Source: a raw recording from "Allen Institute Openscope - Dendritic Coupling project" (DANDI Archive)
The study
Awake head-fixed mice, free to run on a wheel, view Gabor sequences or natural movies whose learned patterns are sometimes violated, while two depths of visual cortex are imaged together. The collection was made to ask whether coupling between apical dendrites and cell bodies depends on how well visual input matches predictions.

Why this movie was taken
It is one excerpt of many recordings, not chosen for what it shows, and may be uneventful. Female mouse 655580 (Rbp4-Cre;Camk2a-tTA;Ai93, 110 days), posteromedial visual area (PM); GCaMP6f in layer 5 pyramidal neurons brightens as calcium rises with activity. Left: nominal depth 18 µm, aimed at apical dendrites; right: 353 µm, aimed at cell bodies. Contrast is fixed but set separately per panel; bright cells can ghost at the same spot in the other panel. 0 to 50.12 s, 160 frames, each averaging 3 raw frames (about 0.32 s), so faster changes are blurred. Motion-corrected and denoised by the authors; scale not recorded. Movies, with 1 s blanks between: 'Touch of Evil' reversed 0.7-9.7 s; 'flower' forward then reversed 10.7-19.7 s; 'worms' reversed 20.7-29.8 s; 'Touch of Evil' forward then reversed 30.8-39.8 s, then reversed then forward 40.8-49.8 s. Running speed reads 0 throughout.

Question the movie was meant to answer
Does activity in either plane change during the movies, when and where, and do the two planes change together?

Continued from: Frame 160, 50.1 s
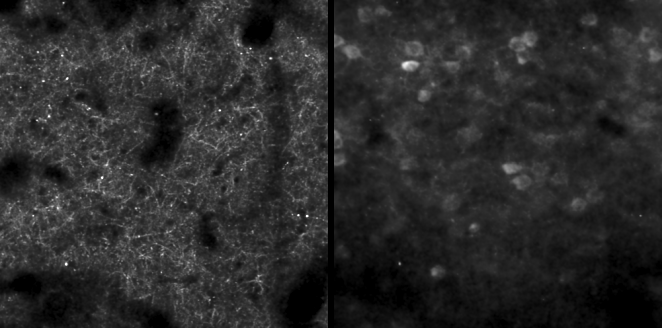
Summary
Layer 5 pyramidal neurons combine input to their deep somata and basal dendrites with feedback to their superficial tufts. Spikes and dendritic calcium events can link these compartments. In this stationary mouse, most somata and tuft branches stayed near baseline, interrupted by brief activity in small, changing groups. Scattered somata fired during the first clip, and a widespread arbor filled at 9.5 s together with a blurred deep soma. Tufts and somata were recruited together at 16.4 s and more strongly at 17.3-17.7 s, then again at 27.4, 41.3 and 47.9 s. Group membership changed but some members recurred: part of the 9.5 s arbor and its blurred soma rose again at 17.3 s, and one ring-shaped soma rose with the same tuft cluster at 1.6, 16.4 and 19.2 s. At 41.3 s a forked dendrite and several somata filled while the habitually bright neuron stayed near rest, yet by 42.2 s it saturated as other tuft segments brightened. That neuron also fired at 5.4, 18.0, 34.0 and 44.4 s. Most tuft transients cleared within a second, though one string of puncta took about 3 s, whereas strongly filled somata often took 2-3 s. Both planes ended quiet, close to their starting appearance.

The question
The movie answers this partly. Activity clearly changes in both planes during movies, in scattered somata and tuft segments. The planes change together more than chance: the areas active in each rise and fall together (rank correlation about 0.6 with sites that could be ghosts excluded, against at most 0.4 when one plane is shifted in time), most clearly at 9.5, 17.3-17.7, 41.3 and 47.9 s. They also diverge: a soma peaks after the overlying tuft dendrite at 27.7 s, some somata lead at 47.3 s, one neuron strengthens as tuft segments fade at 18.0 and 34.4 s, and at 35.0 s tuft branches fill with only one modest deep rise just before. The 41.3 s event follows clip onset by about half a second. Deep transients began somewhat more often in the first 1.3 s of clips (24, against about 13 expected by chance), but with five clips this is only a hint. Reversals bring no consistent broad response, and a tuft segment and a soma brighten during a blank at 20.2-20.5 s. The planes are also co-active in this mouse while it views Gabor patches, so joint activity is not specific to these movies. Single presentations and untraced branches leave movie dependence and same-cell coupling unresolved.

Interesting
1. The ring-shaped soma and a tuft cluster rose together three times, and the soma does not lie beneath the cluster. This is the best candidate for one neuron seen at both depths; confidence is moderate, because shared input could do the same. Tracing the trunk through a volume would settle it.

2. Tuft events sometimes came about a second apart with different branches (16.4 and 17.3 s; 34.0 and 35.0 s; 41.3, 42.2 and 43.2 s). Slow fluctuations in network or arousal state might open windows in which different ensembles fire. Confidence is low, given few events. Longer recordings with pupil tracking, field potentials and a blank screen could test this.

3. Thin dendrites cleared before the soma, probably even within one cell: the round soma stayed raised at 48.9 s after its proximal dendrites had faded by 48.5 s. Slower somatic signals are known in layer 5 [PMC6974354], but a smaller dendritic calcium load or continued somatic spiking could contribute. Electrophysiology with faster imaging of a traced cell could separate these.

4. A compact tuft cluster at 42.9-43.2 s outlasted nearby segments with no bright soma beneath. It may be a local dendritic event, but confidence is low: in V1 layer 5 neurons about 3% of tuft events were confined to one branch and about 1% lacked a somatic event [PMC6974354], so an unseen parent is likelier. Sparse labelling with volumetric imaging of soma, trunk and tuft would show whether the parent fired.

